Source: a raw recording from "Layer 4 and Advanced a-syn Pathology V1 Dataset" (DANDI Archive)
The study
Alpha-synuclein preformed fibrils, which seed Lewy-like aggregates, were injected into mouse primary visual cortex (V1), and neuronal calcium was later imaged there in vivo, in layer 4 (3-6 months after injection) and, in another mouse line, at an advanced stage of pathology.

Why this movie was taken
It is one of many runs collected to follow V1 activity; this is a spontaneous run, 4 months after injection. The file does not say whether this mouse got fibrils or was a control, or whether it was awake. Two-photon imaging of a live Scnn1a-Cre:GCaMP8s mouse; GCaMP8s, mainly in layer 4 excitatory neurons, brightens when they fire and does not label aggregates. Left: fluorescence, fixed contrast. Right: same field, rise above each pixel's 30th percentile in this clip (dF/F), black 0% to white +83%; fine speckle is noise, embossed edges are tissue motion. The clip is a 59.6 s excerpt (raw frames 1195-1794 of 3000, 10 Hz), 4 raw frames averaged per frame, so 0.4 s per frame; rigidly aligned and smoothed; bleaching not corrected. Scale not recorded; view may be rotated or mirrored. The clip was not chosen for what it shows and may be uneventful.

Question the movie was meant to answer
Which cells, if any, change in calcium signal during a spontaneous run, when and where, and are changes isolated or shared across the field?

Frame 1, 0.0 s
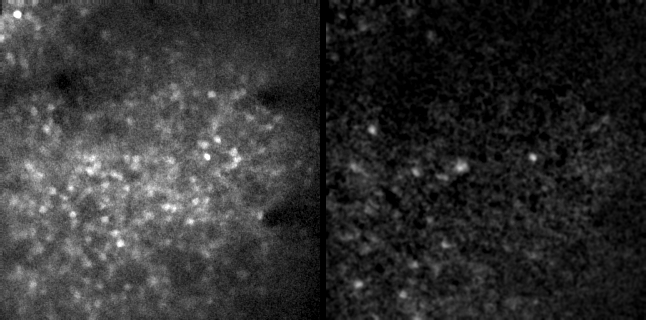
The tissue is primary visual cortex in a live mouse, where GCaMP8s sits mainly in layer 4 excitatory neurons. These cells normally take input from the visual thalamus, excite one another, and pass activity to the upper layers, while local inhibitory cells, unlabelled here, keep firing sparse. When a neuron spikes, calcium enters through voltage-gated channels and the sensor brightens, then fades over a fraction of a second to seconds as calcium is cleared. Without a stimulus, the run tests what the circuit does by itself: single cells firing independently, or groups recruited together. Alpha-synuclein aggregates could disturb that balance, but they are not labelled, and this mouse's treatment is unknown.

At this moment the network is sparsely active. Roughly ten compact, cell-sized spots are above their own baseline, scattered among many labelled somata that stay near theirs, on top of a weak rise of several percent shared across the field. Resting brightness is a poor guide to firing: one bright neuron in the labelled band is also elevated, whereas the very bright cell in the separate corner cluster is not, so its brightness probably reflects high expression or steady calcium. The sharp dark gaps are probably blood vessels. One frame cannot show whether the active cells are rising or decaying.

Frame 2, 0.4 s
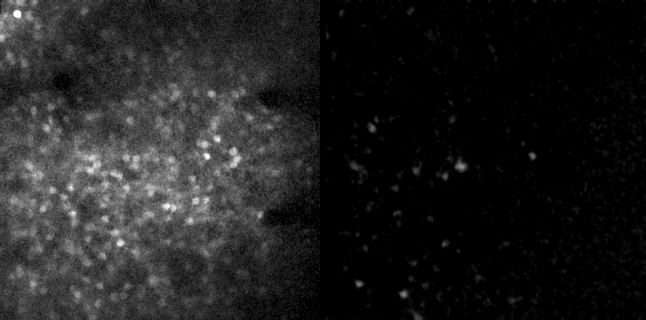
The same sparse set of neurons remains above baseline, and no new group has clearly been recruited. Most of the brightest spots persist in place but are weaker, which fits calcium being cleared after earlier spikes. Several fade faster than the tissue around them, but the bright labelled neuron falls only about as much as its surroundings, so part of the apparent decay is a shared drop.

That drop is about 14% of baseline in 0.4 s and reaches sparsely labelled tissue and even the light collected over the vessels. It could be neuropil, the mesh of axons and dendrites, losing calcium after a brief joint input; GCaMP8s is fast enough, and scattered neuropil light would also reach the vessels. The somata keep their sharpness, so a depth shift is a weaker explanation, but a change in overall signal would look the same. The faint extra spots now visible may only be cells emerging from the lowered haze, so I would not count them as newly firing.

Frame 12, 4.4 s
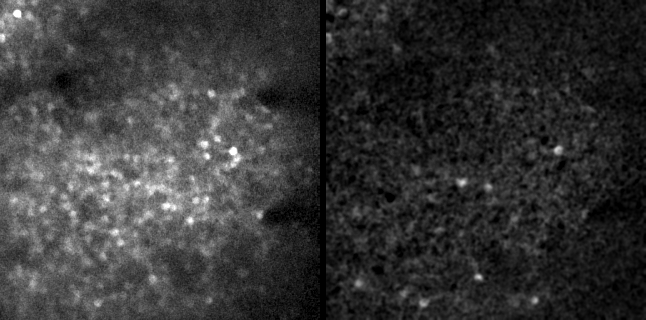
The sparse activity from the start dies away by 1.2-1.6 s, when almost every soma sits near its own baseline, and then a few different neurons come up. Mid-field, one cell beside the earlier strongest spot rises by about 2.4 s and stays elevated to 4.4 s, too long for one brief calcium transient, so it is probably firing repeatedly. In the tight cluster near the vessels, one neuron stays close to baseline until 3.6 s and then brightens sharply at 4.0-4.4 s, the best candidate for new spiking.

By 4.4 s the signal between cells has also risen almost everywhere, including sparsely labelled tissue. Somata soften only slightly, and a soma that rises less than the tissue around it is enough to leave a dark hole in dF/F. A small tissue movement is therefore likely, but it need not explain the whole rise, and shared neuropil input is as plausible. Several compact spots toward the lower edge appear at the same moment; they may be cells entering focus or a few neurons firing together.

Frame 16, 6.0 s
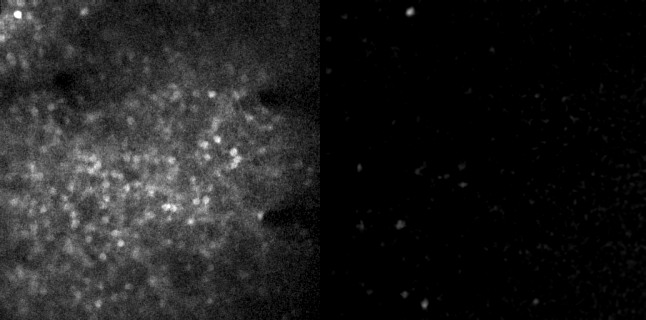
The shared elevation collapses while a few neurons stay active on their own. The rise between cells holds until about 4.8 s, falls over the next second and is gone by 6.0 s. Somata are already sharp by 5.2 s while much of the rise remains, so a brief tissue movement may explain the softening, but the slower fall fits neuropil calcium clearing better.

The neuron in the cluster near the vessels fades within about 0.8 s, consistent with a short burst and rapid calcium clearance. The sustained mid-field cell weakens but remains slightly raised, while its neighbour drops out.

New firing comes up in two separate places. Low in the labelled band, two cells a few cell widths apart rise together at 4.8 s; far away, in sparsely labelled tissue near the corner cluster, one neuron brightens sharply by 5.2 s. All outlast most of the falling background, so they probably spiked, and the lower-band pair hints at local shared input. A lower-edge cell also persists after refocusing, so focus alone explains it poorly; most of its companions fade by 6.0 s, some gradually enough to be clearing calcium.

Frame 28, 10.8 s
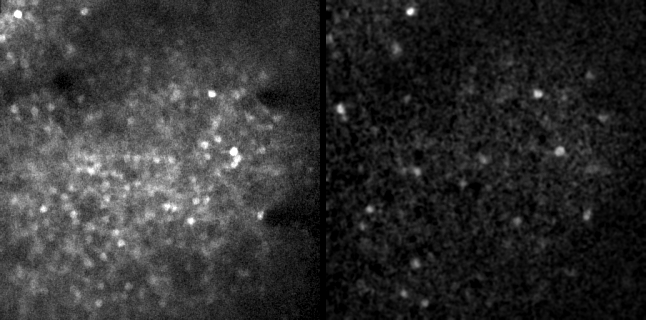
Spontaneous firing becomes more widespread, but through scattered neurons with different time courses. After a brief, patchy rise in the lower labelled band at 6.8 s, more than a dozen cells are up by 9.2-10.0 s, many with little signal around them. Loose shared drive is possible, but there is no single synchronous burst.

The isolated neuron near the corner cluster dims at 6.8 s, recovers by 7.6 s and stays bright, so it probably fires again repeatedly. The sustained mid-field cell also fades, then rebounds at 9.2-10.0 s before falling. In the upper labelled band, a bright neuron climbs from 8.4 s and remains high, while one in the cluster near the vessels builds more slowly and is brightest at 10.8 s, suggesting that spikes add calcium faster than it is cleared.

At 10.8 s, a neuron at the field's edge rises abruptly from baseline, while another beside the lower vessel, already coming up at 10.4 s, stays raised. Somata stay sharp as the background rises slightly, so a depth shift is unlikely and spiking is the better reading for both.

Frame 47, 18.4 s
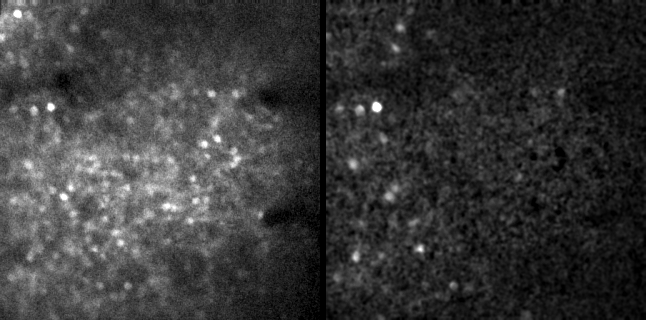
Spontaneous firing moves from neurons scattered across the field to a looser regional group. Most earlier cells fade by 12.0 s, including the one in the cluster near the vessels. The cell beside the lower vessel is still up at 13.2 s despite weaker haze, so spiking explains it better than focus alone.

At 12.8-13.2 s, several neurons in the lower labelled band brighten within the same short interval, with patchy signal between them that is weak elsewhere and a couple of cells joining on the vessel side. About eight start at 12.8 s, more than chance timing would give. This is the clearest sign so far of shared drive, perhaps through common input or recurrent excitation. One fades quickly, while two dip and recover, suggesting renewed spiking. A close pair and another cell join by 16.0 s, and one of the pair becomes the strongest of the group by 16.4-16.8 s. At 17.2 s the background drops almost to zero, yet most of this group stands out, making a focus artefact unlikely.

By 18.4 s, a neuron near the round upper vessel, between the corner cluster and the labelled band, shows the strongest new rise, from undetectable at 17.2 s, with a neighbour rising more weakly. A fainter neuron near the corner cluster comes up in the same moment, so the two may share input. The first is probably firing a burst, although the background has risen again and the tissue has blurred.

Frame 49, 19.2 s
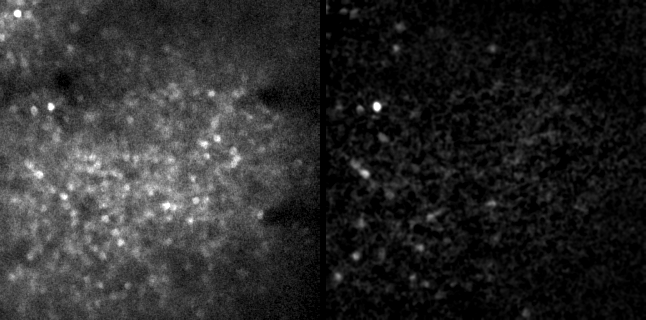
The strongly active neuron near the upper vessel keeps its calcium high while most other cells quieten. It still sits at the top of the dF/F scale at 19.2 s, although the background has fallen by about two thirds and the somata have sharpened again, which supports a real spike burst over a focus effect. Whether it is still firing or has begun to decay is hidden by that ceiling. Its weaker neighbour fades over the same 0.8 s, so the two cells' calcium does not follow the same course.

At the side of the labelled band, a second neuron comes up by 18.8 s against one already raised, then stays bright as the first dims. This is the best new candidate for spiking, perhaps through a shared or local input, though two cells cannot establish that.

The lower-band group is largely fading, consistent with calcium clearance. A few cells there brighten only at 18.8 s, too briefly, and while the tissue is refocusing, to count as renewed recruitment.

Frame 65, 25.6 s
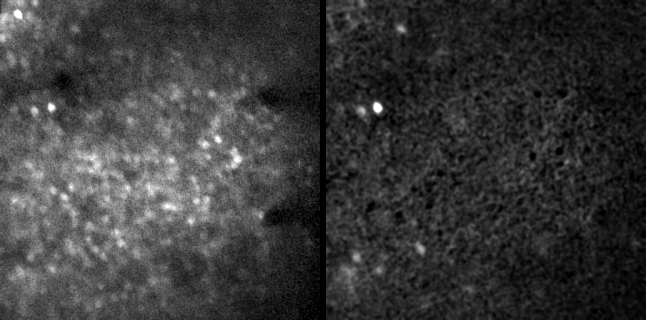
Spontaneous activity narrows to a few neurons, one of them unusually persistent. The cell near the upper vessel stays bright for the whole interval, more than 7 s after it first appeared, whereas GCaMP8s in mouse V1 typically loses half its signal within a fraction of a second once a response ends [PMC10060165]. It weakens slightly at 20.4 s, when dF/F collapses everywhere, then recovers, so it is probably still firing, although slow calcium clearance in that cell could look similar. Its weaker neighbour nearly vanishes at 20.4 s, is back faintly by 20.8 s and builds to about 24.8 s. Renewed spiking or shared input could explain this; some spill of light from the brighter cell is possible.

The neuron near the corner cluster, which came up with the vessel cell, keeps it company: it dips at 20.4 s, returns by 21.2 s and strengthens to 24.0 s. Another low in the labelled band also returns by 21.6 s and strengthens, all before the background climbs, which favours spiking. Of the pair at the side of the labelled band, one stays down and the other only flickers weakly around 22.0 s.

By 25.6 s signal has jumped field-wide within 0.4 s while somata blur strongly into dark holes. Movement is clearly at work, so this is not good evidence of network recruitment.

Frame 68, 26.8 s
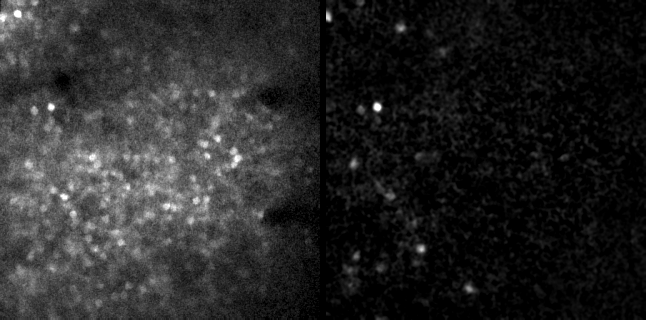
A few separate neurons keep firing, or start, as the field-wide elevation falls away. Somata are sharp again by 26.0 s while about two thirds of the elevation remains, and the background is much lower only by 26.4-26.8 s. A brief movement therefore explains the blur, but the slower fall fits neuropil calcium clearing at least as well as refocusing.

The cell near the upper vessel stays near the dF/F ceiling, supporting sustained calcium. Its neighbour fades, which fits clearance, although losing the haze lowers it too. The cells near the corner cluster and low in the labelled band both outlast the refocusing, so spiking remains the better explanation for them.

Two neurons strengthen against the falling background: one toward the lower edge from 26.0 s, and one at the side of the labelled band, clear only from 26.4 s, which had already fired with the group at 15-19 s. They are well apart and staggered, suggesting independent spiking. A cell at the field's edge in the corner cluster also grows from 26.4 s; spiking is plausible, but sideways movement could have brought more of it into view. At 26.8 s a weaker cell has a faint streak attached, possibly a dendrite, but a single frame cannot establish that.

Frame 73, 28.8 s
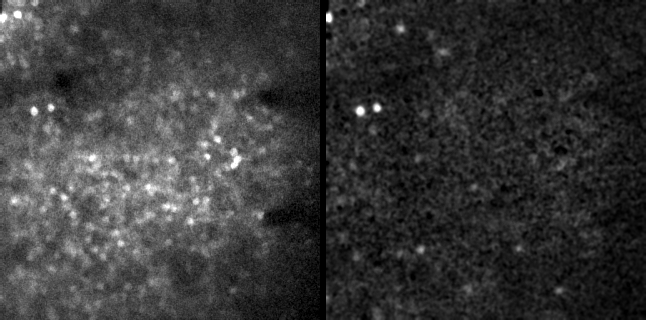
Activity near the upper vessel passes its peak in one neuron while its neighbour ramps up. The neighbour, weakly raised through 27.2 s, brightens from 27.6 s and reaches the dF/F ceiling by 28.0-28.4 s; the long-active cell dims in raw fluorescence but still sits well above baseline. Their opposite courses make spill of light from the first cell an unlikely cause of this rise. The neighbour is probably firing a rapid series of spikes, adding calcium faster than it clears, while the first cell fires less. One may excite the other, or both may share input at different strengths, but one sequence cannot show a connection.

Elsewhere, the neuron at the side of the labelled band and the one toward the lower edge fade, consistent with calcium clearance after brief firing. The cell low in the band lasts until 27.6 s, then weakens, while the field-edge cell stays raised. The possible dendrite does not persist, so it is not supported. Two faint spots toward the lower edge emerge at 27.6-28.0 s as the field-wide background rises again; somata stay sharp through this rise, so weak spiking explains them better than focus, and the background itself may be neuropil.

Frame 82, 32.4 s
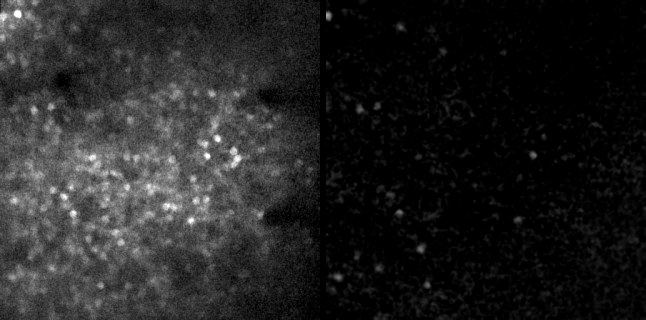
The long burst near the upper vessel ends, and activity shifts toward scattered cells lower in the field. The brighter of the two neurons there holds near the dF/F ceiling until 30.4 s, then drops steeply by 31.2 s. Its partner is already weaker at 29.6 s, partly rebounds at 31.2 s and then falls. Both also dim in raw fluorescence, so calcium is probably clearing as firing slows or stops, not just losing background haze. The staggered decline again argues that each has its own firing pattern.

By 32.0 s, one neuron in the cluster near the vessels rises sharply from near baseline, then weakens by 32.4 s, as expected for a short burst. At about the same time, several lower-field neurons brighten, with patchy signal between them, while another already raised there strengthens. Most remain visible when the background collapses at 32.4 s, which favours spiking over a focus change. Local shared drive is possible, but the group is small and its rises are modest.

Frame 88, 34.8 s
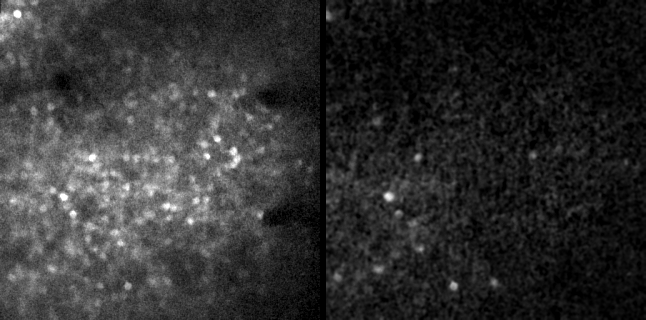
The circuit goes almost silent, then spontaneous firing restarts as a staggered sequence of single neurons rather than a joint burst. At 32.8-33.2 s almost every cell is near its own baseline, and the earlier lower-field activity barely stands out. One neuron in the labelled band emerges at 33.6 s, peaks near 34.0 s and then weakens. Another, lower in the band and part of the close pair that fired at 16-17 s, climbs in steps from barely visible at 33.6 s to the strongest signal by 34.8 s and brightens in raw fluorescence too, so successive spikes are probably adding calcium faster than it clears. Its close neighbour stays only modestly raised.

A neuron in the cluster near the vessels is clear only at 34.4 s and nearly gone by 34.8 s, suggesting a very brief discharge, although its quick loss could partly be tissue movement.

Two lower-edge cells appear at 34.4 s and persist. The background climbs field-wide from 33.6 s, more strongly in the labelled band by 34.8 s. Somata stay sharp as it climbs, so neuropil input is a better explanation than a depth shift, and both lower-edge cells may be spiking, the weaker one less certainly.

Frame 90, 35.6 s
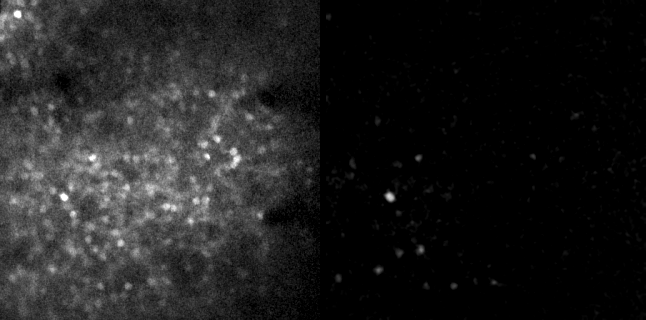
The strongest neuron in the lower labelled band completes its climb, while two neurons below it join briefly. The strong cell reaches the dF/F ceiling at 35.2 s and remains far above its surroundings at 35.6 s, when the background collapses almost to zero, so its stepwise rise was very probably spiking. Its close neighbour nearly vanishes by 35.2 s, showing again that adjacent cells need not fire together.

At 35.2 s, one of the lower two strengthens from a weak rise and the other appears beside it. Both weaken by 35.6 s but outlast the haze, which fits short bursts, perhaps through shared input.

The background drops first in the upper and vessel-side parts of the field, lingering in the lower labelled band for one frame. That uneven fall leaves room for local neuropil calcium, although uneven tissue motion could look similar. Of the two lower-edge cells, the stronger survives dimmer, while the weaker shrinks to a thin streak, so focus or movement may explain it.

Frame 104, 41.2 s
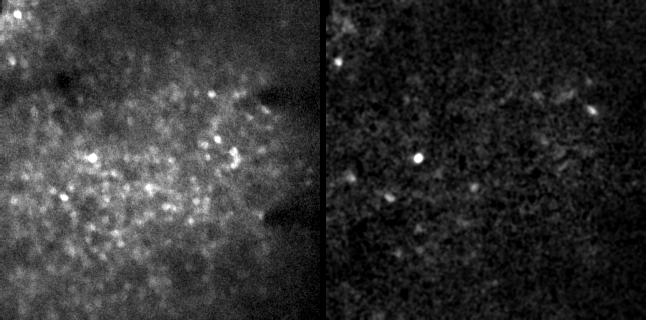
Activity in V1 passes from one strong neuron to several that start almost together after another near-silent moment. The strong neuron in the lower labelled band stays high through 36.8 s, then falls stepwise to a weak signal by 38.4 s. This decline of roughly 1.5-2 s fits calcium clearing as firing tapers, although the final drop coincides with a field-wide collapse. It stays modestly raised when the background returns.

The background jumps back at 38.8 s, and within 0.8 s at least five neurons far apart begin to rise while somata stay sharp: one in the cluster near the vessels, one deep in the lower labelled band, one at the side of the band, the upper-band neuron and one near the corner cluster. The vessel-cluster and lower-band cells peak together at 39.6-40.0 s and both fade by 41.2 s, probably matching short bursts. The upper-band neuron reaches the dF/F ceiling at about 40.0-40.4 s and holds it, and the corner cell also stays high, so those two probably keep spiking. Shared drive at the start is the better reading, after which each cell follows its own course; coincidence is still possible.

Beside the upper of the two vessels at the field's side, another cell strengthens at 41.2 s, but its elongated shape and the blurred, raised background leave movement or focus possible.

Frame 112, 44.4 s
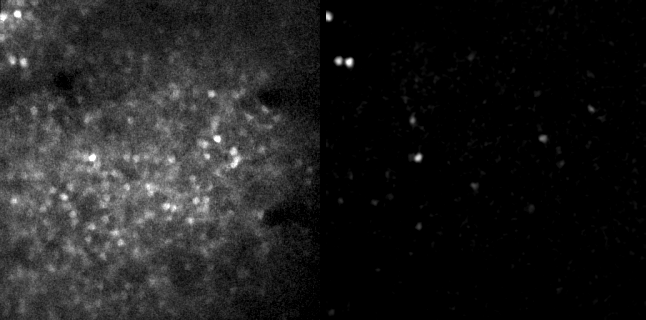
Spontaneous activity becomes concentrated in a few strongly active neurons, including two neighbours near the corner cluster. The cell already active there is joined by 41.6 s by a second, scarcely visible in raw fluorescence at 41.2 s. Both stay bright after the background collapses at 44.0 s, so spiking is very likely. The partner's abrupt start and slow loss suggest an initial burst followed by more spikes. By 44.4 s the first cell is dimmer than its partner, so they may share input without firing identically.

The vessel-cluster neuron that peaked near 39.6 s fires a second burst, strongest around 42.0-42.4 s and fading by 44.4 s, and the distant lower-band neuron that accompanied it before rises and falls with it again, more weakly. This repeat makes shared drive more likely for those two. The upper-band neuron stays near the ceiling until 44.0 s, then starts to decline as firing probably slows.

The field-edge cell in the corner cluster, raised earlier at 26-32 s, becomes distinct again by 42.8-43.2 s and outlasts the haze. Spiking is plausible, but sideways movement could also have brought it into view. The elongated signal beside the upper side vessel weakens, leaving its origin unresolved.

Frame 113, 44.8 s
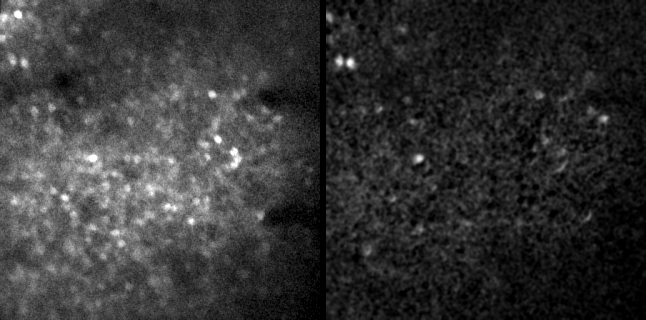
The strongest spontaneous activity continues in three neurons, the upper-band cell and the pair near the corner cluster, while most weaker signals fade or are lost in a returning field-wide haze. The upper-band cell is still well above its surroundings, so its decline is slow and a few further spikes may be sustaining it. The pair dims slightly in raw fluorescence but remains prominent, as expected if calcium clears gradually with little new firing.

The field-edge cell loses much of its dF/F. The whole field softens in this frame, so blur and a small displacement may explain part of that, though its calcium may also be clearing. The neuron in the cluster near the vessels is falling toward baseline.

A cell near the upper of the two side vessels brightens and is the best candidate for new spiking. However, thin crescents flank somata in and near that vessel-side cluster, showing tissue displacement, so this cell and the faint new spots elsewhere are not yet convincing recruitment.

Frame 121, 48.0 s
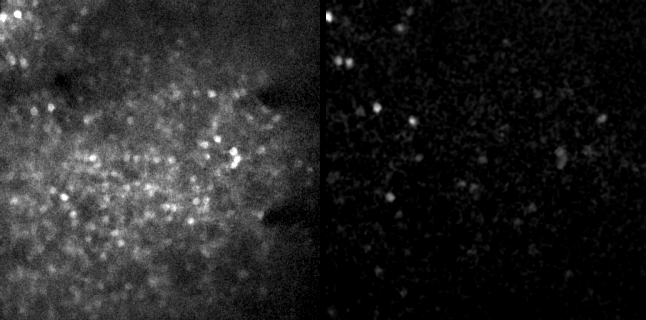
Spontaneous firing passes from the upper-band neuron to several cells that start together. The upper-band neuron falls gradually to nearly baseline by 48.0 s and dims in raw fluorescence, as expected if firing has largely stopped and calcium is clearing. The pair near the corner cluster also fades, but more slowly and almost together.

At 45.2 s, with somata sharp again, the lower-band neuron that dominated at 35-37 s jumps up within 0.4 s. Two weaker cells below it rise in the same step, and so do the neuron near the round upper vessel, which held its calcium high from 18 s, and its earlier companion near the corner cluster. The lower-band cell then declines over nearly 3 s, fitting one burst with few later spikes, while the upper-vessel neuron climbs to a peak near 46.8-47.6 s, and another at the band's upper margin builds from 45.6 s; both probably keep spiking. Most survive the background collapse at 48.0 s, so focus alone explains them poorly. The joint start favours shared input, and the vessel cell and its companion have now begun together twice, though each cell then follows its own course.

The field-edge cell regains brightness and holds it, making activity more plausible, although movement at the edge remains possible. The cell near the upper side vessel peaks at 45.2 s and again at 46.8 s and stays up in between while the tissue is sharp, so spiking is likely there too.

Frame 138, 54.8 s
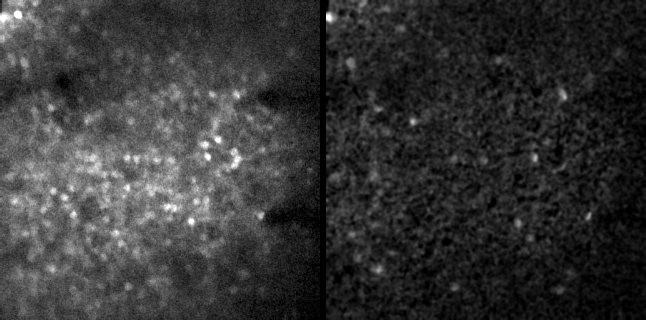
Spontaneous firing thins to a few persistent neurons, with no group recruited together. At the upper margin of the labelled band, the two active cells diverge: the neuron near the round upper vessel declines from 48.0 s and is lost by 53.6 s, as expected when calcium clears, with its companion near the corner cluster fading over a similar period. The other stays high to about 50.4 s, weakens by 52.0 s and recovers by 53.2 s, so it probably keeps firing intermittently. The lower-band cell is almost gone by 49.2 s.

A lower-edge neuron, faint at first, is clear at 52.4 s when the background has collapsed, and persists to 54.8 s, which favours slow, repeated spiking over focus. The field-edge cell also remains bright through that collapse, strengthening the case for sustained calcium there. The pair near the corner cluster no longer fades together: one cell is lost by 53.6 s while its partner lingers, so their shared decline was not tight coupling.

At 54.8 s, cells near both side vessels brighten, but the haze, dark holes and crescents return, so displacement may explain them.

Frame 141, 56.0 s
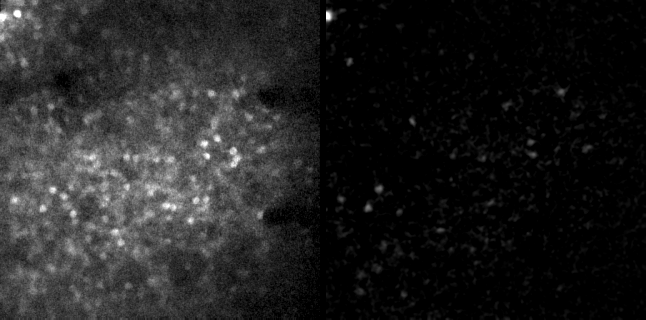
A small group of neurons at the side of the labelled band, away from the vessels, becomes active together as the field-wide haze falls away. One is visible by 55.2 s, strongest at 55.6 s and already weaker at 56.0 s. Two others emerge at 55.6 s and are brighter at 56.0 s, when a fourth, fainter cell also stands out. Because these rises oppose the collapsing background, spiking is likely, and their closeness allows local shared input. They are modest, though, and somata sharpen at the same time, so refocusing may exaggerate them.

The cell near the upper of the two side vessels becomes compact and bright at 55.2 s, then drops within 0.4 s and is weaker still by 56.0 s. A brief discharge is possible, but displacement remains an alternative. The signal beside the lower vessel is gone by 55.2 s, which favours movement there, whereas one neuron in the cluster near the vessels stays raised from 54.8 s through 55.6 s as the tissue sharpens, which favours spiking. The brightest lower-edge neuron fades to near baseline by 56.0 s, while the field-edge cell stays high, extending its sustained calcium.

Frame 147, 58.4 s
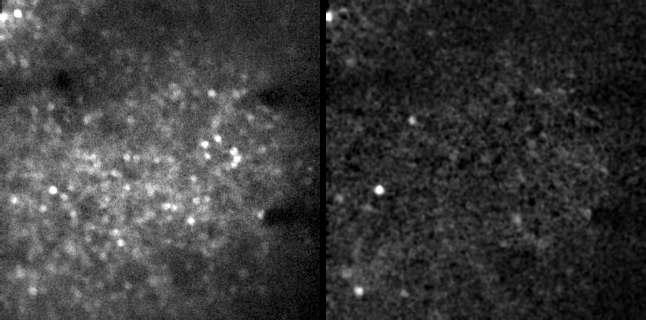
Spontaneous firing restarts in staggered single neurons. In the cluster near the vessels, the cell that was up around 55 s jumps again at 56.8 s, weakens over the next 0.8 s and is lost by 58.4 s, consistent with a short burst and rapid calcium clearance. The persistent neuron at the upper margin of the labelled band peaks again at about 57.2 s and then declines slowly, so a few later spikes may be sustaining its calcium.

One member of the small group at the side of the band weakens to near baseline at 56.4-56.8 s, then climbs stepwise from 57.2 s to the dF/F ceiling at 58.4 s. Its raw fluorescence brightens too, and much of the climb comes while the haze is low, so repeated spiking is very likely. Its neighbours remain weak, which weakens the case for local recruitment. A distant lower-edge neuron rises from 57.2-57.6 s on a similar course; shared drive is possible, but so is coincidence.

The field-edge cell remains high. At 58.4 s the haze returns with dark holes among the vessel-side cells, so displacement may explain the faint signals there.

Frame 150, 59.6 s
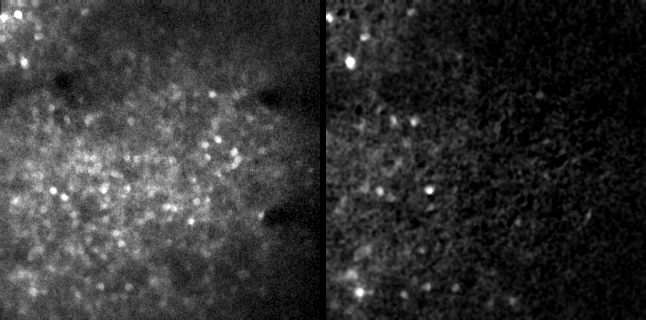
Spontaneous firing passes again from one neuron to others nearby and far away. The neuron at the side of the labelled band holds the dF/F ceiling until 59.2 s and is then only moderately raised at 59.6 s, dimming in raw fluorescence too, as expected when spiking stops and calcium clears. Deeper in the band, another cell goes from barely visible at 58.8 s to the ceiling at 59.2-59.6 s, very probably a burst. Near the corner cluster, the second member of the earlier pair climbs to the ceiling by 59.6 s while its former partner stays at baseline, and another cell a few cell widths away peaks abruptly at 58.8 s and weakens, so neighbours again diverge. The lower-edge neuron that rose from about 57.6 s is also at the ceiling at 59.6 s.

Several cells start within 0.4 s at 58.8 s, as the field-wide signal reaches its highest level of the clip, but somata blur at the same time, so joint recruitment is uncertain. The haze falls first on the vessel side and lingers in the other half, where most active cells lie. Local neuropil input could explain this, but so could tilting tissue, which leaves the weak lower-edge spots appearing at 59.2 s uncertain.

The clip ends as it mostly ran: staggered activity in single neurons, with occasional loose groups starting together and no convincing field-wide burst.

